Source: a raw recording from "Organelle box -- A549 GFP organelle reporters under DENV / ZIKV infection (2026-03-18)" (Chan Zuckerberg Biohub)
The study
Live A549 human lung adenocarcinoma cells, each well carrying one GFP-tagged organelle marker, were imaged in 3D every 6 h on a spinning-disk confocal, either uninfected or infected with Dengue or Zika virus. The collection allows organelle markers and cell appearance to be compared across these conditions.

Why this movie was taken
It is one field of an uninfected control well (B3), one of several for this marker; fields of a well may overlap and are not independent replicates. Nobody chose it for what it shows. Left: GFP-VPS35 (retromer / endosomes), a maximum projection that may not span the whole cell depth, gamma 0.7, fixed contrast; the brightest parts can saturate. Right: label-free phase, one plane, reconstructed from brightfield. No channel reports infection. 0.353 µm per pixel. Four frames, at 0, 6, 12 and 18 h after the first; in infected wells filming began a few hours after virus was added. Two frames had no cells in focus and are black; the record does not say which. Cells can move, divide or detach unseen between frames. Bleaching, drift and focus are uncorrected.

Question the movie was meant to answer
In uninfected cells, how are the VPS35 signal and the cells' number, shape and position arranged in each usable frame, and does anything differ between frames?

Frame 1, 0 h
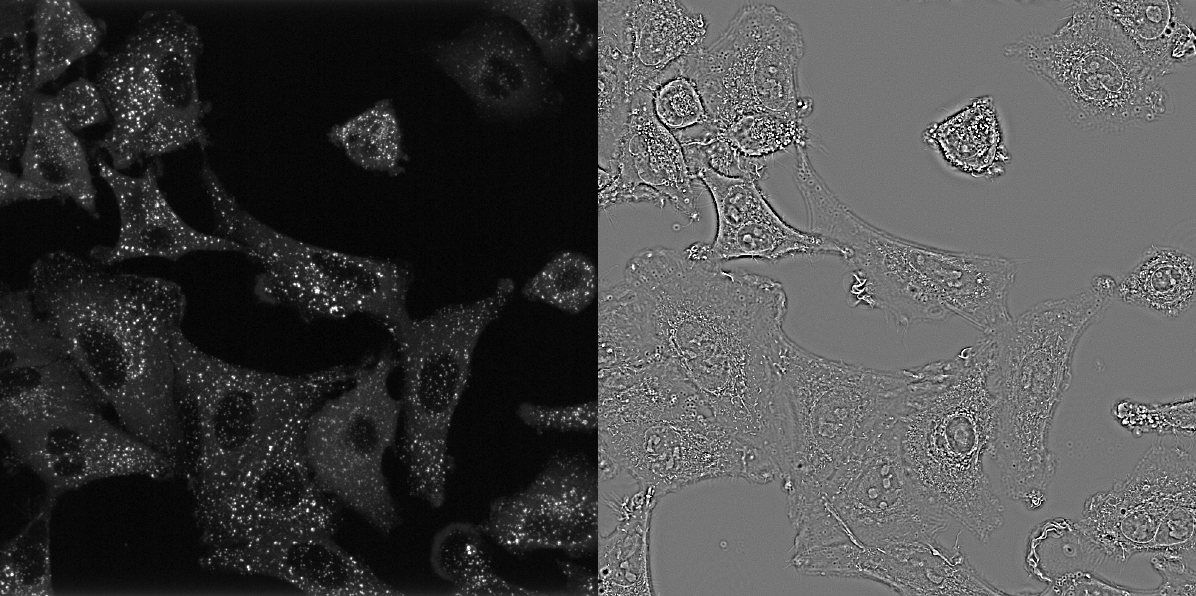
VPS35 is the core of retromer, the complex (with VPS26 and VPS29) that shuttles between the cytosol and endosomes. In other work, Rab7 and sorting nexins recruit it to endosomal membrane (PMC6031384), where it helps sort receptors and transporters back to the Golgi or plasma membrane, sparing them from lysosomal degradation (PMC4231307). This uninfected well gives the baseline for how retromer and cell shape vary without virus.

Here both pools are visible: VPS35 puncta, presumably endosomes, stud the cytoplasm over a fainter cytosolic haze, while nuclei stand out as dark ovals. The puncta seen across some nuclei probably lie above or below them, merged by the projection.

The A549 cells, with about 26 nuclei in view, cover a little over half the substrate, some joined in flat patches and others isolated. Two or three already appear to hold two nuclei, clearest in a compact, angular cell beside the upper group. Retromer organisation differs between neighbours. The elongated cell bridging two groups has large, bright puncta on one side of its nucleus. In its thin margin, VPS35 caps a loop about 5 µm across that matches an oval body in phase, probably a swollen endosome or macropinosome. The adjoining cell has finer, scattered puncta, and another in the lower patch has more haze and small puncta. One isolated cell is compact with blunt protrusions; whether it is spreading or retracting cannot be told from one frame.

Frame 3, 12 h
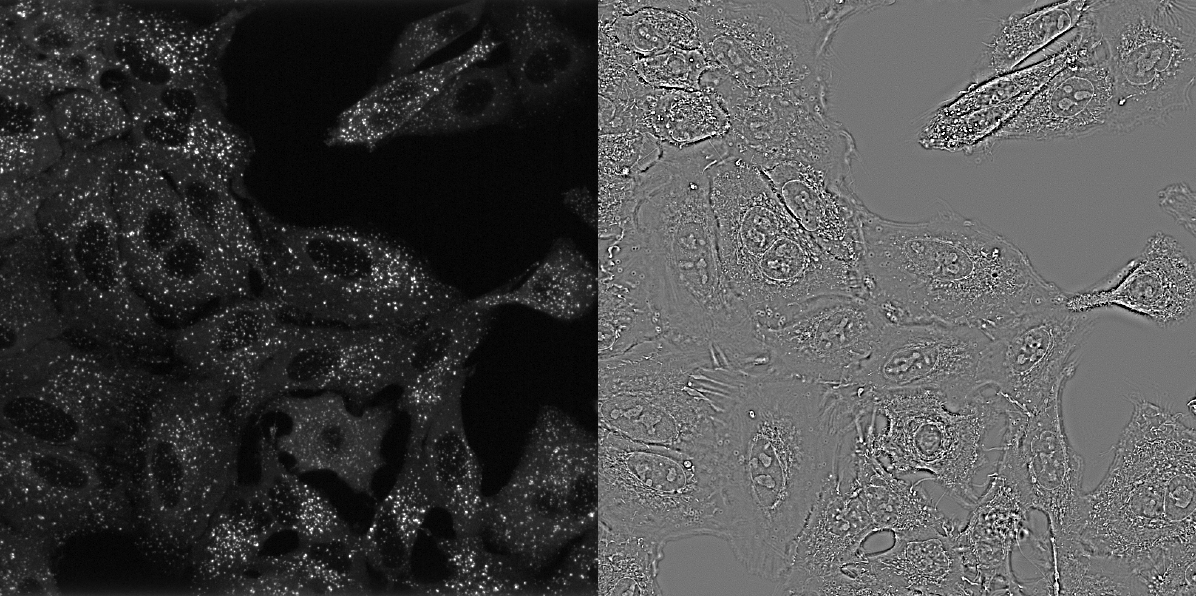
The lower and left-hand patches have joined into one sheet over these 12 h, closing the large gap beneath the bridging cell; cell cover rises from 55% to 73%. The upper group is still a separate island, and another cell is tethered to the sheet only by a narrow process. About 35 nuclei are in view, against about 26. Division alone could nearly supply this, since A549 cells elsewhere double in about 24 h (PMC7781920), but spreading and migration into the field probably contribute; no mitosis is caught. One cell in the new sheet holds two nuclei and is probably the two-nucleus cell of the first frame, now spread flat, so its state need not be new. The isolated compact cell's place is taken by an elongated body with the same bright puncta and apparently two nuclei along a dividing line, reaching the upper group: probably the same cell, perhaps after dividing.

Retromer keeps its two pools: VPS35 puncta, at an unchanged density of about 31 per 1000 µm² of cell, over equally bright haze. Several cells gather puncta on one side of the nucleus, perhaps where microtubules concentrate endosomes near the Golgi, while neighbours keep theirs scattered. The large ring is no longer evident.

The hazy, finely punctate cell in the lower patch is probably still there, now with concave edges, gaps around it and about 30% less area, so it has pulled in. If so, its VPS35 pattern is a lasting trait, perhaps of expression level. Such variation arises without virus.

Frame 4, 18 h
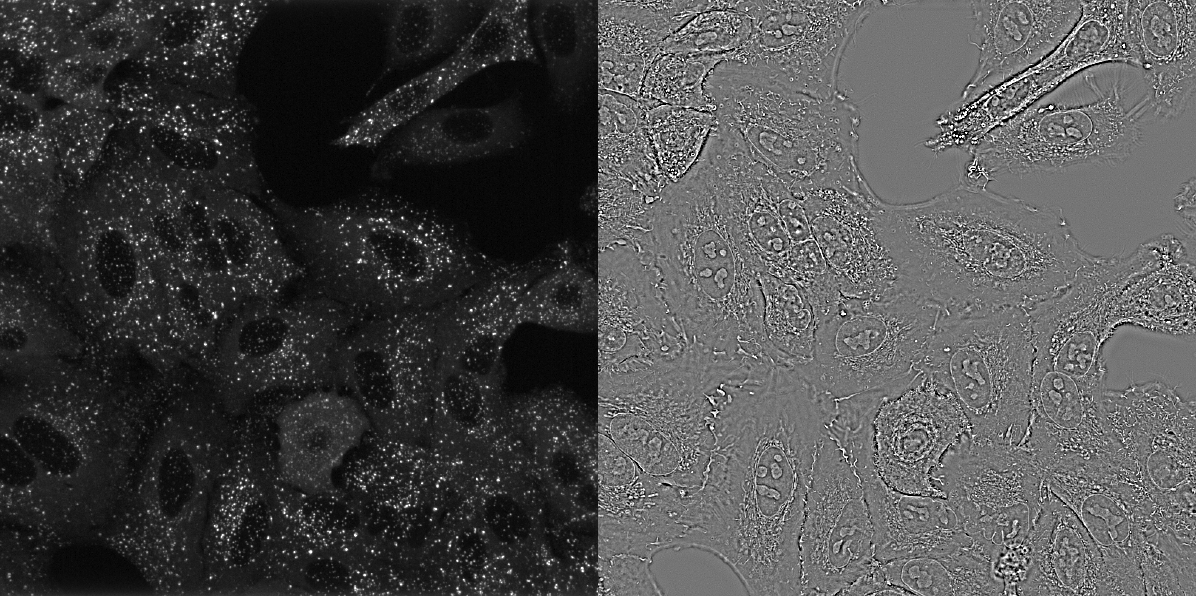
The sheet is still closing: cell cover reaches 84%, neighbours have spread into most of the gaps around the hazy, finely punctate cell, and the open bay beside them has lost about two-thirds of its area. The tethered cell now joins the sheet broadly. The hazy cell lost its concave, pulled-out edges and is now smoother-sided, with one gap left, but its area hardly changed; most of its shrinkage came before 12 h. Crowding or weaker adhesion could explain this; there is no sign it is dying.

Its strong haze, about twice that of a typical cell, and fine VPS35 puncta persist, supporting a lasting trait. However, haze also covers much of its nucleus and its phase contrast is strong. Its mean signal has risen since 0 h while its total has not, as expected if the cell is thicker rather than making more VPS35.

Endosome position is less stable. The cell at the free edge, probably the same one, had puncta massed on one side of its nucleus and now has them around it, so one-sided clustering can change within 6 h.

Retromer otherwise looks unchanged, with puncta over haze at the same density per cell area. A small granular round body in the lower sheet carries almost no VPS35 puncta, so it is probably debris or a dead remnant; a similar granular patch lay close by at 12 h.

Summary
Retromer cycles between the cytosol and endosomes, where, in other work, it returns receptors and transporters to the Golgi or plasma membrane (PMC6031384). VPS35 shows both pools throughout: puncta, presumably endosomes, over cytosolic haze, with mostly dark nuclei. The cells around this stable arrangement change much more.

At 0 h, A549 cells with about 26 nuclei form separate patches covering 55% of the field. By 12 h most patches have merged into one sheet, with about 35 nuclei and 73% cover, though an upper island stays apart. Division could supply most of this, as A549 cells elsewhere double in about 24 h (PMC7781920); spreading and migration into the field probably contribute, but no mitosis is caught. By 18 h cover is 84% with just under 40 nuclei, the bay on one side has narrowed, a cell once tethered by a thin process is broadly joined to the sheet, and most small gaps are filled.

Retromer differs from cell to cell. One cell probably keeps its strong haze and fine puncta throughout while retracting, mostly before 12 h, and then becoming smooth-edged. Another's endosomes, massed beside the nucleus at 12 h, surround it at 18 h.

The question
The movie answers most of it. The 0, 12 and 18 h frames all show cytoplasmic VPS35 puncta over haze, varying between neighbours without virus. The clear difference is in the cells: separate patches at 0 h, a joined but gapped sheet at 12 h and a tighter one at 18 h, with more nuclei each time. Puncta density stays near 31 per 1000 µm² of cell and the haze is steady, so no field-wide retromer redistribution or strong bleaching is evident; the brightest puncta are slightly smaller at 18 h, which focus or cell flattening could explain. Six- to twelve-hour gaps prevent most cell tracking and cannot reveal endosome movement. Only the 6 h frame is black, as in two other fields of this well, so the record's "2" probably names frame 2 rather than a count, and the other times stand. Those fields also fill in over time, but fields of one well give no replication.

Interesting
1. The two-nucleus cell at 12 h was probably already so at 0 h. Its nuclei lie beside a third at 12 h, and four crowd there at 18 h, two of them smaller. This could reflect a recent division, further nuclear division without cytokinesis, or packed neighbours. Confidence is low; membrane and DNA labels with imaging every 10 minutes would decide.

2. The hazy cell loses about a third of its area by 12 h, then its outline rounds as neighbours spread, and haze increasingly covers its nucleus. It may be being squeezed by crowding or losing adhesion. Its mean signal rises without a rise in total, which favours thickness over new expression. I am fairly sure of the shape change, but not its cause. Compare VPS35 with a volume dye in full-depth stacks, and follow the cell with adhesion and caspase reporters.

3. The sheet's edge beside the large upper gap is a smooth, concave arc at 18 h, less even at 12 h. It could be an actin cable under tension between cells, as concave edges favour in other epithelia (PMC12527913), or simply a spreading lamella. The bridging cell alone had such an arc at 0 h, so a multicellular cable is not required. Confidence is low to moderate; F-actin and myosin labelling, then laser cutting to look for recoil, would distinguish these.

